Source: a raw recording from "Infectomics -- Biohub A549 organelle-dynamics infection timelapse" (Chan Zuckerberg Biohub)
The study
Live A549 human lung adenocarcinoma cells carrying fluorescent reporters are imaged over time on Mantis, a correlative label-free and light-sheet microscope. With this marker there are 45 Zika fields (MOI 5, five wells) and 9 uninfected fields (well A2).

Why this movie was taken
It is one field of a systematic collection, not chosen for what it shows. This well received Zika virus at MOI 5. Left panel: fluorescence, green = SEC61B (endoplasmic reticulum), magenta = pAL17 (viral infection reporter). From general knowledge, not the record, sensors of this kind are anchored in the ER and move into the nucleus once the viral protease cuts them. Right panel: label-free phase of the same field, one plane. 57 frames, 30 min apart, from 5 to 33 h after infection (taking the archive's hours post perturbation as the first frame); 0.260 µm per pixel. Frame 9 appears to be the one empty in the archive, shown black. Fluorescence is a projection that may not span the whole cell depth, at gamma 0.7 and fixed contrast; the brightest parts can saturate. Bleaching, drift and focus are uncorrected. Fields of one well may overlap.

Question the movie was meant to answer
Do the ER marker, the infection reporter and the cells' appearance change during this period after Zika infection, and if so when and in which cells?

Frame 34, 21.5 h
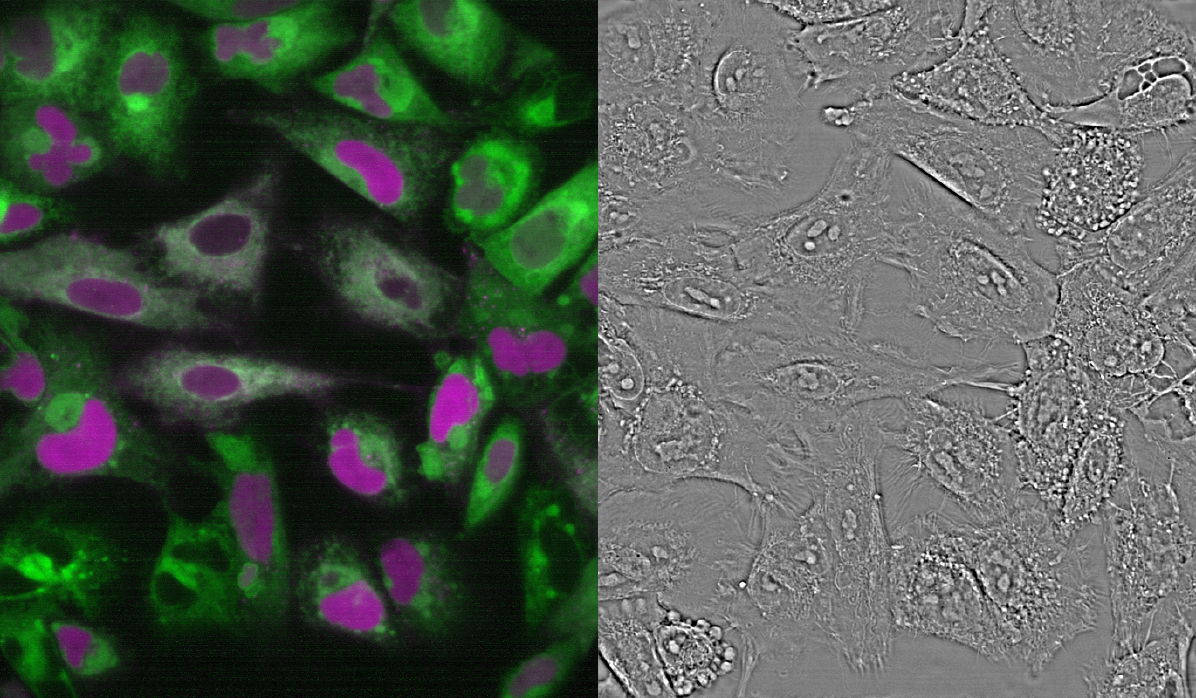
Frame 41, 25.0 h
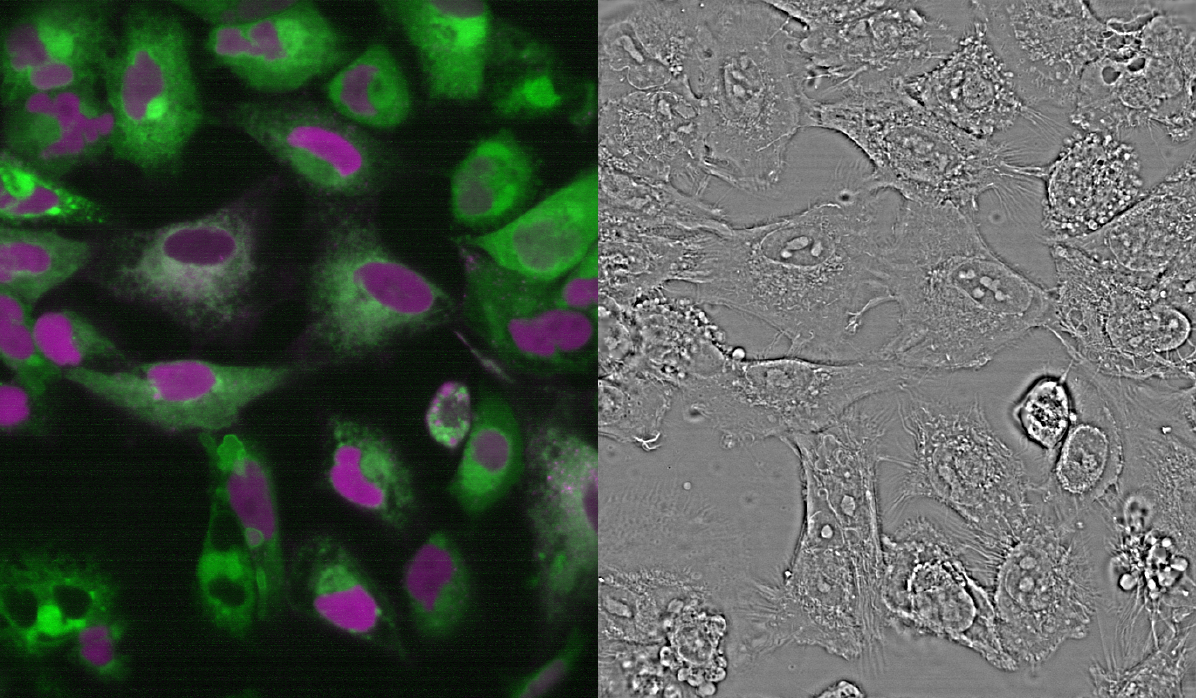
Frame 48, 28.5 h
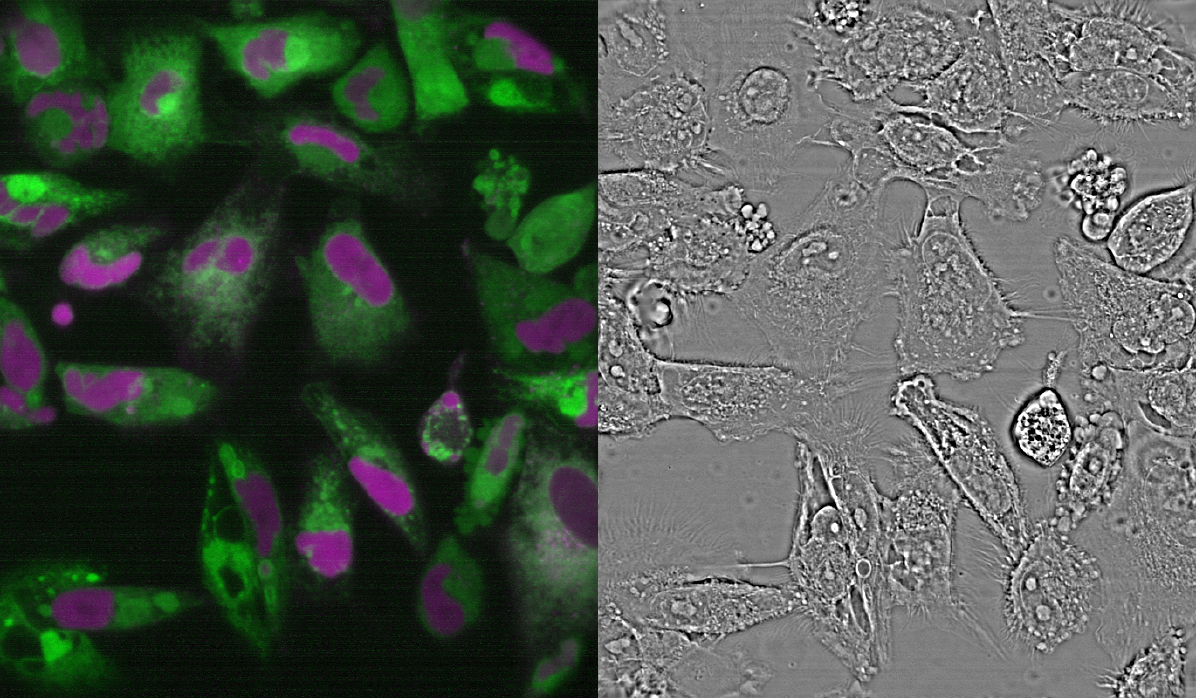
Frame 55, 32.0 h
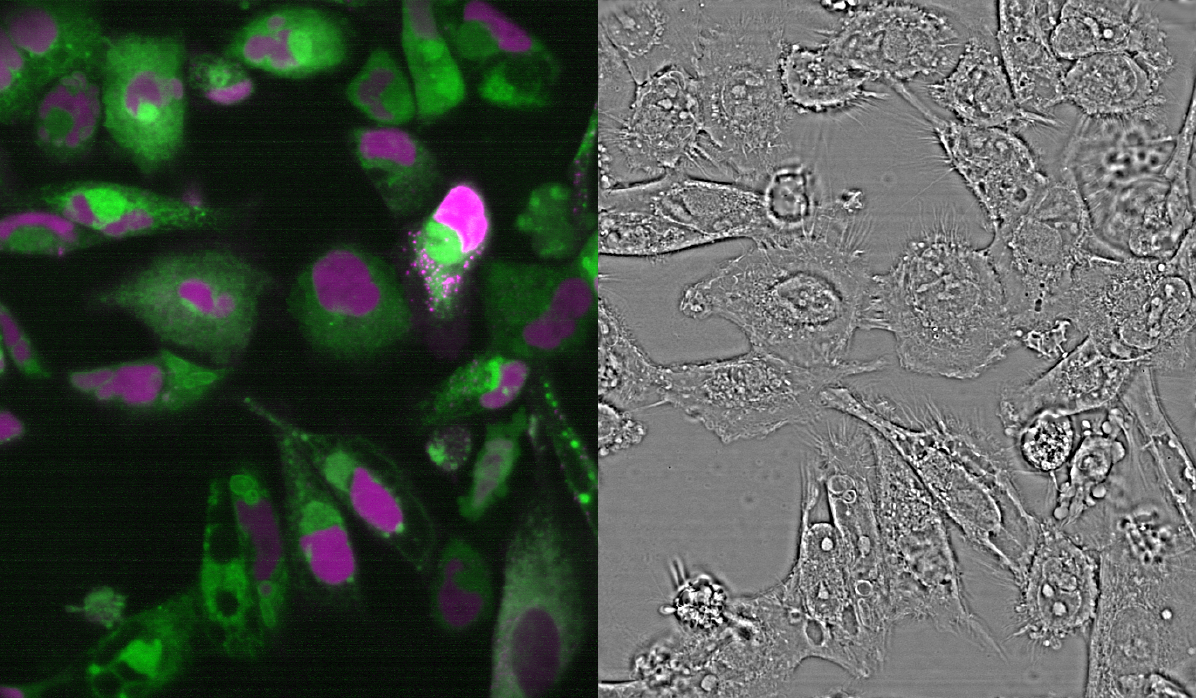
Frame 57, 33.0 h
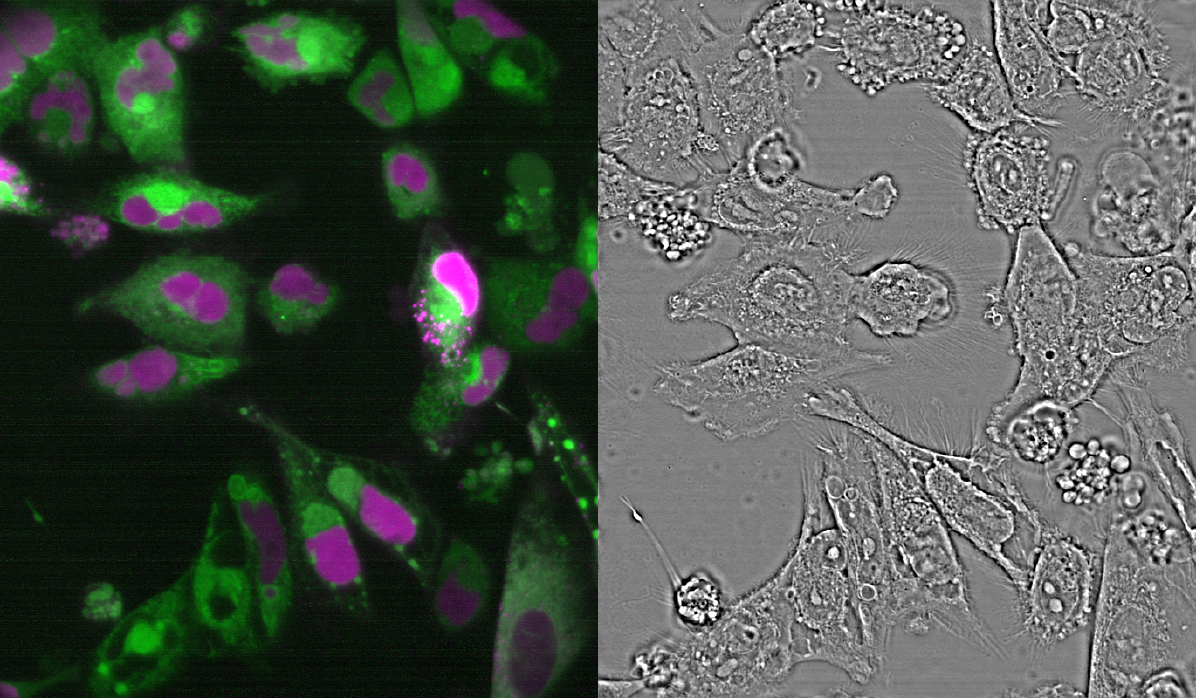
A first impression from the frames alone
SEC61B loses its reticular texture and nuclear contrast before contraction or fragmentation. Seen: at 24 h the right-hand cell still has a paler oval nucleus inside bright ER. By about 26.5-28 h SEC61B fills it almost evenly with no clear nuclear gap, and it fragments by 29.5 h. The central-right cell has a visible reticulum at 25-27 h but a smooth, homogeneous SEC61B signal by 29-32 h without a clear nuclear rim, hours after its reporter rise, and then shrinks. Inference: ER may fragment or dilate finely, or the fluorescent tag may be released into the cytosol by proteolysis, giving a pre-death state. Thickening of the cell in a projection, or focus loss, is the main alternative. The central-right cell stays spread during the change, which thickness explains less well.

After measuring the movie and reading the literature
Nuclear contrast lost at apparent failed cell division
In one Zika-exposed cell the dark nuclear space in the ER signal vanished as the cell seemed to start dividing, stall and die; other dying cells kept it until the last frame, and ER smoothing in a second cell was matched in an uninfected one.

The finding joins two cells as one pre-death ER state. That claim came out against: 4 of 4 other well-framed dying cells, the central-right one included, kept a dark nuclear gap and nuclear reporter until the last frame before fragmentation or contraction. Tests that would settle cause (chromatin or caspase labels, z-planes) are not available.

The right-hand cell is one real case of contrast loss. Its reporter was nuclear from 21 to 25.5 h, three- to fivefold above cytoplasm, then fell to 0.92 within one interval at 26.0 h, with cytoplasm rising as nucleus fell. SEC61B still outlined a nucleus in that frame. Its nuclear/cytoplasmic ratio then rose from about 0.65 to 0.84-0.89 at 26.5-27 h. An irregular dark centre returned at 27.5-28 h, the cell rounded, and by 29.5 h it was in fragments.

This resembles mitotic entry. Two reporter-positive cells in two other wells released nuclear reporter in one interval, divided about 1-1.5 h later and regained nuclear reporter. An uninfected dividing cell showed a similar dark centre. The inference is that the right-hand cell broke down its nuclear envelope, failed to divide for about 3.5 h and died. Against this, it rounded later and less completely than the two dividers, and their SEC61B stayed structured instead of filling evenly. Envelope rupture remains a rival. Zika-linked mitotic abnormality and death are reported in neural progenitors (PMC5180086). One cell cannot show that Zika caused this stall.

The central-right cell is different. Its texture fell from about 0.14-0.17 to 0.10-0.13 at 28 h, but the nucleus never filled: ratio 0.19-0.28. That part of the observation is wrong, and it argues against a freed tag. A neighbour kept its texture in the same frames and smoothed later, which argues against focus. Yet the cell was equally smooth at 19.5-22 h, and one of two uninfected cells measured fell from 0.17 to about 0.09. Two other cells smoothed and were still present at 33 h; one regained texture.

Smoothing followed reporter entry by about 3.5-5.5 h in 3 of 3 cells of one field. This is suggestive, but projection, cell shape and depth could produce it, and area was not measured. Weak nuclear contrast in bright cells is ordinary, being present in uninfected fields.

Conclusion: the observation is half right and the shared interpretation is not supported. The striking part is best read as one apparent failed mitosis; the remainder is a change in ER packing not shown to be specific to infection.

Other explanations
Shared pre-death ER state (first reader): under 5%. Against: 4 of 4 other dying cells kept the nuclear gap; U and L smoothed without dying by 33 h.
Release of the fluorescent tag: about 5%. For: grey nuclei and an even, organelle-poor lamella in R long before. Against: grey nuclei also occur uninfected; C stays at N/C 0.19-0.28.
Non-mitotic nuclear envelope rupture or unusual early apoptosis in R: about 17%. For: late, incomplete rounding, even SEC61B fill. Against: checks.
Virus-driven fine reorganisation of ER in C, U, L: about 30%. For: asynchronous onset after reporter entry. Against: K1 uninfected; L's texture rose again.
Projection: could produce or exaggerate C's smoothing and R's loss of gap once it rounds; it cannot easily produce the one-frame reporter spread. Focus or bleaching: about 5%; U kept texture when C was smooth. Whole frames, not averages, were compared; 30-min sampling limits all timings.

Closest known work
Nearest opened: PMC5180086 (searched passages): Zika in neural progenitors; live imaging of mitosis abnormalities and death of progeny after division. Same: infection with faulty mitosis and death. Differs: cell type, chromosome readouts. What is left as new is only one A549 cell with protease-reporter release marking apparent mitotic entry before death.
PMC9093132 (abstract opening only, a check, not opened): Zika-induced mitotic catastrophe in neural progenitors by unscheduled mitotic entry; the closest idea for R.
PMC9640912 (opened, passages): protease-released nuclear fluorophore with an ER marker; same sensor logic; passages read do not describe division or ER smoothing before death.
PMC10754076 (opened, passages): Zika concentrates ER in perinuclear compartments; passages read do not report loss of reticular texture before death.
PMC3154265, PMC5278668 (abstract openings only): mitotic death without Zika.

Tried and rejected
Fixed-patch texture and first R boxes ignored the 20-px title strip; redone. Automatic nuclear-rim contrast failed because segmented nuclear area jumped severalfold, so loss of the rim in C is not quantified. C's texture mask was small (381-775 px) at frames 41-46, weakening the pre-drop value. The texture measure detects visible drops but is not specific, since it also falls in an uninfected cell. The whole-cell reporter sum for R drifts with mask area (one frame, 39, merges a neighbour), so strict conservation is not shown. Not done: cell area, a census of mitoses and deaths, matched uninfected statistics, analysis of A4 and B3.

